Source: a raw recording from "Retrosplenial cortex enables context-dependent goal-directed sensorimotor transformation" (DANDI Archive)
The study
Thirsty head-fixed mice learn to lick for water within 1 s of a 3 ms deflection of one whisker, but only while one of two background noises plays; the noises alternate every 20 trials. Licking after a 10 ms tone is always rewarded. The authors image the left dorsal cortex to ask how context changes activity flow from sensation to movement.

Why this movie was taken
It is one of many recordings, not chosen for its content. Awake male, jRGECO1a (brighter means more neuronal population calcium; mouse line inferred), widefield through the cleared skull; single cells not resolved. One dF/F panel: anterior right, lateral up, midline along the bottom; the top right corner is outside the brain and may flicker. Pixels 27.8 µm before or after 2x enlargement (unclear). 200 frames, 0 to 29.85 s, 0.15 s each (15 raw frames averaged), 0.8 px smoothing, each pixel's 25th percentile subtracted; black -5.6%, white +7.4%. No haemodynamic, motion or bleaching correction, so blood volume and movement also alter brightness. Pink noise (whisker rewarded). Whisker deflections: 2.9 s (first lick ~3.2 s, water), 15.0 s (first lick ~15.2 s, water), 27.4 s (no lick response). Other movements are not listed; no laser is listed.

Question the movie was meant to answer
Where and when does cortical brightness change around each whisker deflection, and does it differ between trials with and without licking?

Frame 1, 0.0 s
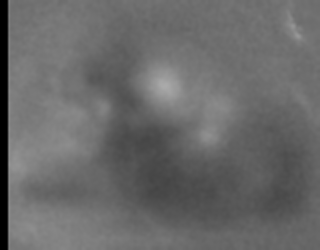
The dorsal cortex of this awake mouse is active before any listed stimulus, with a patchy, probably spontaneous or movement-related pattern. In mice generally, deflecting one whisker evokes two focal responses, in primary and secondary whisker somatosensory cortex, and activity then spreads to motor areas (PMC8285666). Licking engages more anterior motor areas, including the tongue-jaw region. Here, pink noise marks the context in which whisker-evoked licking earns water, so the three deflections let us compare sensory activity with and without a lick. jRGECO1a brightens as calcium enters firing neurons, but each point sums many cells and their processes, and uncorrected blood volume and movement add to it.

Now, 2.9 s before the first deflection, the strongest activity is a compact lateral focus between whisker and tongue-jaw somatosensory cortex, probably an intermediate face area, with a weaker focus anterior and medial to it, perhaps face or forelimb sensorimotor cortex. Self-generated face or limb movement could drive both, but neither is recorded here. Whisker cortex itself is near baseline, much of the medial and frontal cortex lies at or below its own low-activity baseline, and posterior, probably visual, cortex is modestly brighter. Motor areas therefore show no broad activation.

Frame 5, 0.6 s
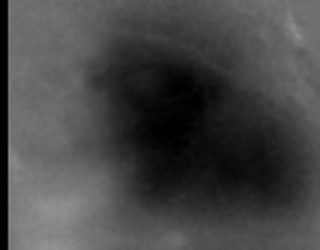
Sensorimotor cortex falls into a widespread low-activity state, with no stimulus listed. The face-area focus and its anterior companion persist at 0.15 s, then fade over the next 0.3 s. By 0.6 s, somatosensory cortex and much of the adjoining motor cortex have dropped well below their baselines, the tongue-jaw and frontal areas mostly in one 0.15 s step, after whisker cortex had already dimmed by 0.45 s. Posterior lateral cortex dips earlier, at 0.15 to 0.45 s, and has largely recovered by 0.6 s. Medial cortex was already low at the start, so areas enter the pause at different times rather than all at once, but no single travelling front is clear.

This is probably a spontaneous fluctuation in which many neurons pause together and calcium is cleared. In quiet wakefulness, excitatory neurons of mouse barrel cortex show slow membrane fluctuations that weaken during whisking (PMC10263341). Blood-volume changes usually develop more slowly, though they may deepen the fall, and movement could contribute to the abrupt final step.

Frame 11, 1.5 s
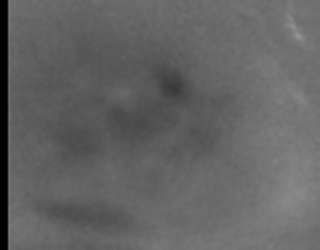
Sensorimotor cortex completes its pause and returns to near baseline, still with no listed stimulus. The low state deepens until 0.9 s around two centres, lateral somatosensory cortex and anterior medial, probably motor, cortex; both reach the display floor, so their true depth is hidden. Recovery is uneven. A small patch in probable whisker cortex rebounds first, by 1.05 s. Frontal cortex recovers mostly between 1.2 and 1.35 s, and the last area is a lateral face core between whisker and tongue-jaw cortex, leaving a small remnant at 1.5 s. Neurons are probably resuming firing locally, on top of shared drive from thalamus or arousal systems; uncorrected blood volume or movement could contribute.

Posterior lateral cortex dims again at 0.75 s and from 1.05 to 1.35 s. A posterior medial strip, perhaps retrosplenial cortex, is newly dim at 1.5 s. Motor cortex has regained baseline without broad activation.

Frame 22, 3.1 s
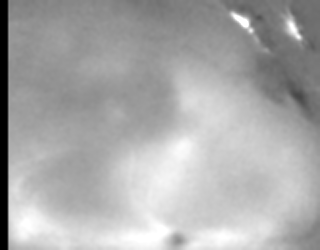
After another spontaneous swing, the cortex shows a probable whisker response that gives way at once to broad activation. By 2.1 s two foci brighten, one near whisker cortex and one near tongue-jaw cortex, around a quieter core. By 2.4 s that core and frontal cortex have dropped into a second, shallower pause while posterior lateral cortex stays brighter.

At 2.9 s the core becomes a compact bright focus. It lies in front of whisker cortex, which is still low, so it is probably a rebound from the pause rather than the whisker response. At 3.0 s small foci appear together in primary and secondary whisker cortex, about 3.8% and 2.3% brighter than 0.15 s before. They occur where and when other recordings of this task show a response, fitting whisker input through thalamus, although similar spots also arise spontaneously. Tongue-jaw and frontal cortex rise in the same frame as the cortical edge starts to flash, so movement begins before the first lick at about 3.2 s.

By 3.1 s probable limb sensorimotor cortex is about 6.6% above baseline and frontal cortex is active, so lick preparation or other movement now dominates. The bright midline and posterior medial corner are poor evidence for firing, because licking brightens them as much or more in a calcium-insensitive mouse.

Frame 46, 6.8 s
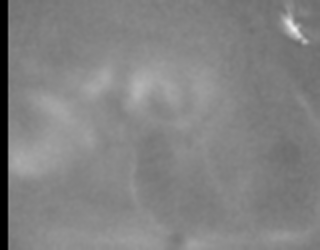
Activity now narrows from a brain-wide state during licking to a lingering limb-area response, then subsides. From 3.3 to 3.8 s a strong focus in tongue-jaw somatosensory cortex saturates the display, joined by frontal cortex, while whisker cortex is comparatively quiet. This fits tongue and lip contact with water and lick commands. The bright midline of this period is probably largely movement or blood. The broad activation has largely collapsed by 4.3 s, as the edge flashes of licking also lessen.

A medial patch, probably limb and trunk sensorimotor cortex, peaks at 4.2 s and stays bright and changes shape through 5.0 s, outlasting the face focus. Continued firing from paw movement or posture is likelier than indicator decay alone. It fades by 5.6 s. At 6.0 s whisker and tongue-jaw areas brighten around a mottled centre, and by 6.5 s a band from whisker-side face cortex to the tongue-jaw area is active, which by 6.8 s has shrunk to small foci beside modest posterior, probably visual, activity. No stimulus is listed, so this is probably unlisted face movement or a return of spontaneous activity. A steady bright edge patch from about 5.3 s suggests a changed head or brain position, and vessel-like lines show that blood volume or motion still contributes.

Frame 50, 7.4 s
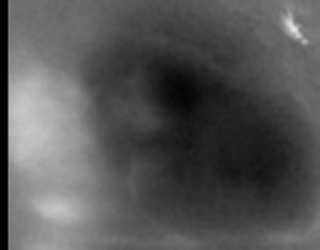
Sensorimotor cortex drops into another deep pause about 4 s after the first lick, while posterior, probably visual, cortex becomes more active. Frontal cortex dims first, from 6.9 s, and medial cortex by 7.2 s. At 7.0 s a lateral band, from the intermediate face area toward tongue-jaw cortex, brightens briefly. It breaks into two weak remnants by 7.2 s, and by 7.4 s its former territory holds the deepest trough, with most of the surrounding sensorimotor cortex also low. Posterior lateral cortex brightens from 7.0 s to about 4% above baseline, and a posterior medial patch, perhaps medial visual or retrosplenial cortex, swings from dim to bright.

This supports a returning spontaneous rhythm. A local burst probably ends as neurons fall silent and calcium clears, while visual areas follow separate drive. Opposite changes across a sharp boundary, while the bright edge patch stays steady, argue against a uniform motion artefact, though blood volume may contribute. The face area can therefore flare without a listed stimulus.

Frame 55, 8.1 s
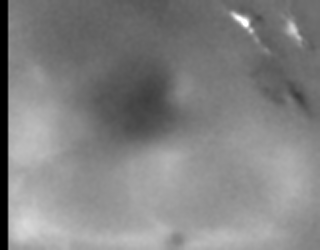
Sensorimotor cortex reaches its deepest pause yet, then is abruptly reactivated. Lateral somatosensory cortex reaches the display floor first, at 7.5 s, and by 7.7 s its trough has merged with the frontal motor trough. Frontal cortex begins to recover at 7.8 s, and most frontal and medial cortex jumps back to or above baseline in one 0.15 s step by 8.0 s. At 8.1 s medial, probably limb or trunk, and frontal areas are modestly bright, while a core just in front of whisker cortex stays low. Posterior lateral cortex stays bright throughout.

New edge flashes at 8.0 s, coinciding with the jump, suggest brain motion, so the mouse probably began to move or became aroused. In mice generally, whisking weakens slow fluctuations in barrel cortex (PMC10263341); movement or arousal may have ended this pause, though motion may exaggerate the step, especially along the midline. The lateral core again recovers late, so broad reactivation does not require it to lead.

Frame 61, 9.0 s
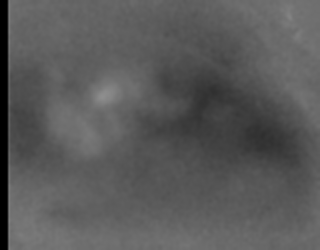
The brief reactivation of the cortex collapses, and a patchwork of local pauses replaces it. At 8.2 to 8.4 s a focus brightens at the tongue-jaw border of the quiet core, close to where activity was strongest after the first lick, perhaps from mouth input or an unlisted lick. Most of the activation is gone by 8.6 s as the edge flashes weaken, fitting a short movement or arousal episode. This sequence resembles a weaker version of the lick-period pattern without a listed deflection, so such a pattern need not be whisker-evoked.

The whisker region then moves out of step with its neighbours. By 8.7 s a small focus brightens in or just in front of it while separate patches behind and in front dim. By 9.0 s activity has extended backward, and low activity has spread to posterior cortex and forward through somatosensory into frontal, probably motor, cortex. Local firing probably resumes in whisker cortex as surrounding networks fall silent; uncorrected blood volume could deepen the dimming but poorly explains these rapid, opposite local changes.

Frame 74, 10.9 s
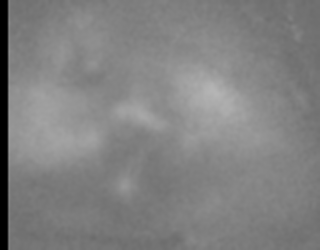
Sensorimotor cortex passes through another full silence-and-recovery cycle with no listed stimulus. At 9.3 s a round patch in or just anterior to barrel cortex, forward of the 9.0 s focus, stays active inside a deepening trough across somatosensory and motor areas. By 9.6 s the trough has engulfed it, probably because its neurons join the pause. Frontal and medial cortex recover substantially by 9.9 s, leaving a lateral somatosensory core low, so this late recovery is a recurring feature.

Posterior lateral, probably visual, cortex again runs out of step: it brightens as the core falls, then dims sharply by 10.4 s as sensorimotor cortex recovers. Small foci reappear around barrel cortex at 10.7 s. By 10.9 s posterior cortex and an anterior somatosensory area, perhaps mouth or forelimb, are active together, with a smaller medial focus. Opposition between the regions is therefore not fixed. Shared arousal or movement could recruit them, but there are no clear new edge flashes; blood volume may add to the broad brightening.

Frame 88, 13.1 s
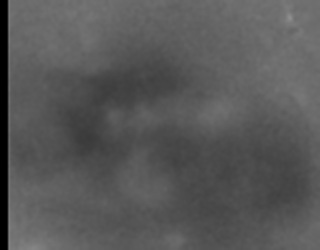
The cortex enters another brain-wide activation with no listed stimulus, then falls back into a pause. At 11.3 s medial cortex dims while a band beside whisker cortex and posterior lateral cortex stay active. At 11.6 s a compact focus in front of whisker cortex, in the intermediate face area, flares to about 5% while posterior cortex is low, and the first edge flash appears. By 11.7 s frontal cortex is active and the edge flashes are strong, so the mouse probably moved or became aroused; the bright midline is probably largely motion or blood.

By 11.9 s activity condenses into two strong foci, one in tongue-jaw cortex and one medial, probably limb or trunk cortex. Similar places were active after the first lick, so this pattern is not specific to rewarded whisker trials; an unlisted lick or paw movement could drive it. Both fade by 12.3 s. A compact focus behind the tongue-jaw site stands out at 12.8 s, probably renewed local firing, while the surrounding cortex dims. By 13.1 s low activity spans lateral somatosensory and frontal cortex, leaving weak islands.

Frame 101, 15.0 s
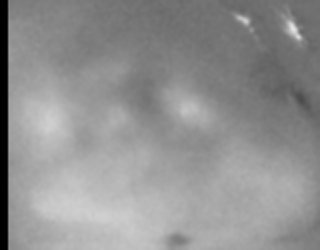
Sensorimotor cortex passes through another pause, then enters broad activation around the second deflection. Most of it is already low at 13.2 s; a flare beside whisker cortex interrupts this at 13.3 s, and from 13.5 s lateral somatosensory and frontal cortex lie in a deep trough. Frontal cortex has largely recovered by 14.1 s, leaving the lateral face core low again. Posterior, probably visual, cortex pauses separately at 14.4 s, rebounds with the posterior medial cortex at 14.55 s, then dims again. At 14.7 s probable whisker cortex is the most active area, before the listed deflection, and by 14.85 s tongue-jaw and frontal areas are slightly low.

At 15.0 s posterior, medial and frontal cortex jump up together, with one focus in posterior cortex and another in or next to tongue-jaw cortex. No new focus appears in primary or secondary whisker cortex, where activity was already raised, so a whisker response is not resolved in this frame. Edge flashes show brain motion about 0.2 s before the first lick. Movement, arousal or lick preparation probably contributes, and the frame timing cannot establish that the deflection triggered the activation.

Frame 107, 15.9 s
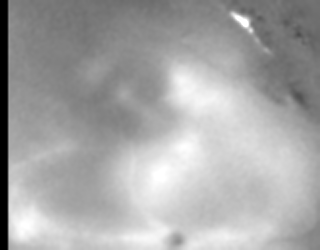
Licking now engages a face-to-frontal sensorimotor network, followed by medial limb areas. The broad activity at 15.0 s fades from posterior and medial cortex by 15.3 s, so it was mostly a separate, earlier phase; whisker cortex also declines, showing no clear separate response. The tongue-jaw somatosensory focus instead strengthens by 15.2 s, near the first lick. At 15.3 s a band extends from it toward frontal cortex, and by 15.5 s its core saturates the display and the whole band is bright.

The band runs from tongue-jaw somatosensory through tongue-jaw motor to anterolateral motor cortex, probably combining lick commands with feedback from tongue, lips and water. Its somatosensory end strengthens first, but the frontal end was already raised at 15.0 s, so 0.15 s averages cannot name a leader. As the band weakens from 15.6 s, a medial, probably limb or trunk, patch grows, reaching about 7.4% by 15.9 s, perhaps through paw or postural movement. The midline and posterior medial corner also brighten, but licking does this in a calcium-insensitive mouse too. Edge signals persist throughout, yet that control shows no such band or limb patch, making motion alone a poor explanation.

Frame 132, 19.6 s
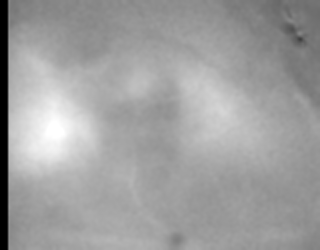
After the second reward, activity passes from face and limb sensorimotor cortex to whisker and then visual cortex. At 16.5 s the tongue-jaw focus and the medial limb or trunk patch both saturate the display. They then separate: at 17.1 s the face focus dominates, but by 17.7 s it has faded and the medial patch has strengthened again. Indicator decay cannot explain that regrowth, so the limb area is probably driven anew, perhaps by paw or postural movement after drinking; an edge patch brightens at the same time, so motion may add to it.

From 18.0 to 18.5 s a strip at whisker cortex reaches its strongest activity so far, with a posterior lateral focus, as the limb patch weakens. Self-generated whisking could drive it. The tongue-jaw area returns at 19.1 to 19.4 s, and by 19.6 s probable visual cortex is strongly active around a compact core. No visual stimulus is listed; spontaneous firing, arousal or eye movement could drive it.

Somatosensory cortex stays above its baseline, so the deep pause seen about 4 s after the first trial's lick does not recur here. Changing edge signals suggest continued brain motion.

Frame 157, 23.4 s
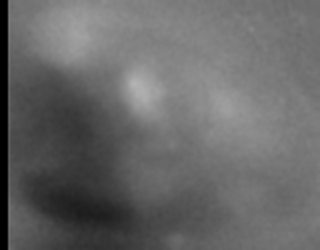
The cortex passes from visual activity through a face burst and a brief movement-like state into mainly posterior dips, with no listed stimulus. The visual focus shrinks by 20.3 s. By 20.9 s the intermediate face area and the tongue-jaw area in front of it are strongly active while the posterior midline dims, and by 21.2 s visual cortex has dropped to below baseline. By 21.6 s the somatosensory activity surrounds a small quieter core, perhaps as local populations stop firing at different times.

At 22.2 s a compact tongue-jaw focus and a medial limb patch are active, while whisker cortex is comparatively quiet. Strong edge flashes indicate brain motion, so unlisted movement or licking probably contributes, and the bright midline may be mostly artefact. This has largely faded by 22.8 s.

Probable visual and retrosplenial cortex then dip together at 22.95 s, partly recover, and dip again at 23.4 s, while a focus beside whisker cortex and a posterior lateral patch, near auditory cortex, are active. The dips are brief, but they show that low activity need not centre on sensorimotor cortex. The sharp regional contrast, with edge flashes nearly absent, favours neuronal differences over motion, though blood volume may deepen the dimming.

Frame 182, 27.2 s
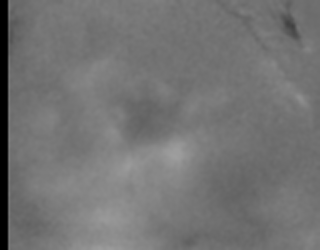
Activity now passes between posterior, face and midline areas in short local episodes, then settles into a modest medial activation. At 23.7 s a focus beside whisker cortex flares to about 6% for a single frame with no listed stimulus, so that region can fire strongly unprompted. By 24.0 s a focus in probable visual cortex is active, and an arc of activity borders a quiet face core. By 24.6 s visual activity reaches the rear of whisker cortex, while a patch near tongue-jaw cortex dims. At 24.8 s probable retrosplenial cortex and an anterior face area brighten together with almost no edge signal, making motion an unlikely cause. Retrosplenial cortex dips at 25.2 s, supporting the idea that it can change separately.

At 25.9 s the balance reverses: somatosensory cortex is active around a small quiet core, strongest in the tongue-jaw area, as posterior cortex dims. This mostly fades by 26.6 s, with another brief retrosplenial dip at 26.4 s. Local recurrent firing and shifting thalamic drive could produce such changes.

By 27.2 s limb and posterior midline areas are modestly active, whisker cortex is near baseline, and returning edge signals suggest movement. The cortex is therefore neither in a deep pause nor at a still baseline.

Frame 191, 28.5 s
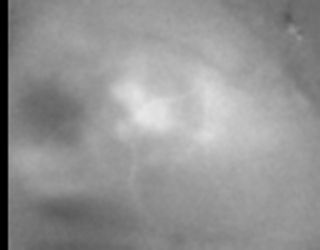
The third deflection, which drew no lick response, coincides with a visual-cortex burst and a weak whisker-cortex rise, and strong somatosensory activity comes only later. Probable visual cortex brightens by about 5% in one step at 27.3 s, too close to the 27.4 s deflection to order in these averaged frames. Arousal or an eye movement may have driven it.

At about 27.5 s a small focus appears in primary whisker cortex, at the site of the first-trial response, as that area rises from 1.8% to 3.1%; secondary whisker cortex rises less. This is probably a weak whisker response, but such spots also arise spontaneously and activity spreading from visual cortex could contribute. The face area in front stays comparatively quiet through 27.6 s.

That area then strengthens, through 28.2 s toward tongue-jaw cortex, and by 28.5 s it is strongly active, about 1.1 s after the deflection and too late for direct thalamic input, so recurrent firing or self-generated face movement is likelier. Visual and posterior midline cortex have meanwhile gone quiet.

Frontal cortex brightens only moderately, without the saturating face-to-frontal band of the second trial, consistent with no lick. Weaker edge signals make motion a poor explanation.

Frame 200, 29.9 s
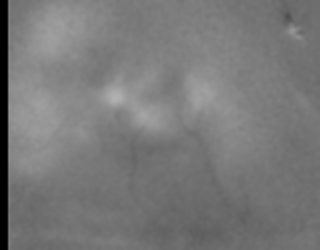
The late somatosensory burst peaks without recruiting a lick-like network, then gives way to posterior activity. The intermediate face area and the tongue-jaw area in front of it are both strongly active at 28.9 s. The front area fades first, leaving an oblique strip bordering whisker cortex that largely collapses by 29.4 s. Visual and posterior midline cortex recover meanwhile, and two posterior foci, in probable visual cortex and near auditory cortex, become the most active sites. The posterior midline dims again by 29.7 s, and small whisker-region and face foci return, probably through local recurrent firing.

Vessel lines turn from bright to dark after the burst, so a delayed blood-volume rise may deepen the late dimming, though small brain motion could also do this.

Across the three trials, a probable whisker response is clearest in the first, unresolved in the second and weak in the third. Licking accompanied strong tongue-jaw, frontal and limb activity, whereas the no-lick trial stayed more local. Similar unprompted episodes mean these single trials cannot isolate a whisker-evoked response with certainty.

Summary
The dorsal cortex of this awake mouse keeps alternating between shared low-activity pauses, local bursts and broad activation, and the whisker deflections arrive on top of this. Sensorimotor cortex dims together near 0.9, 2.5, 7.7, 9.7 and 13.7 s. Frontal cortex usually recovers before a lateral face core lying between whisker and tongue-jaw cortex. Broad activations accompany the first two deflections and occur near 8.1, 11.9 and 22.1 s without one, probably with movement, unlisted licking or arousal.

After the first lick, tongue-jaw and then medial limb areas stay active to about 5 s. After the second, a band from tongue-jaw to frontal cortex peaks near 15.5 s, probably combining lick commands with feedback from tongue and lips, and limb cortex is strong again at 17.9 s. Whisker cortex peaks at 18.5 s and visual cortex at 19.6 s, with no stimulus listed. The third deflection draws no lick; face and tongue-jaw cortex burst only at 28.5 to 28.9 s.

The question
Partly. In the first trial, primary and secondary whisker cortex brighten together as small foci at 3.0 s, matching the known focal pair (PMC8285666); the stronger focus at 2.9 s lies in front of whisker cortex and is probably a rebound. In the second, whisker cortex is already active at 14.7 s and no separate response stands out at 15.0 to 15.2 s. In the third, a weaker focus appears in whisker cortex at about 27.5 s, just after a visual burst. Licking trials then show strong tongue-jaw, frontal and limb activity; the no-lick trial does not show this network. The bright midline during licking is not evidence for firing, because a calcium-insensitive mouse shows it too. Similar unprompted events, brain motion, 0.15 s averaging and only three trials prevent firm assignment to the whisker or to the lick decision.

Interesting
1. Deep sensorimotor pauses recur until 13.9 s but do not return in the 15 s after the second deflection; later dips, at 22.95 and 23.4 s, are brief and posterior. Arousal may have changed. Confidence is high for the difference in this clip and low for the cause. Simple bleaching is unlikely, as it would dim the later period, but slow blood-volume change could contribute. Pupil and face video with haemodynamic correction across many rewards would test this.

2. Posterior and somatosensory cortex sometimes move in opposite directions (7.4, 10.4, 25.9, 28.5 s), yet over the whole clip visual and face areas correlate positively (r about 0.4) and oppose each other only once the shared global signal is removed, a step that can itself create opposition. Shared arousal plus local competition could explain this. Confidence is low that they truly alternate. Lagged correlations over long corrected recordings, then local silencing of one region, would test it.

3. After the second reward, the medial limb patch strengthens again from 17.4 to 17.9 s, well after the face focus fades; a limb patch also outlasts the face focus after the first reward. Paw or postural movement after drinking may drive it separately. Confidence is moderate that indicator decay is not the cause, and low about the movement, since the edge signal changes at the same time. Paw tracking with mapped limb cortex would test this.

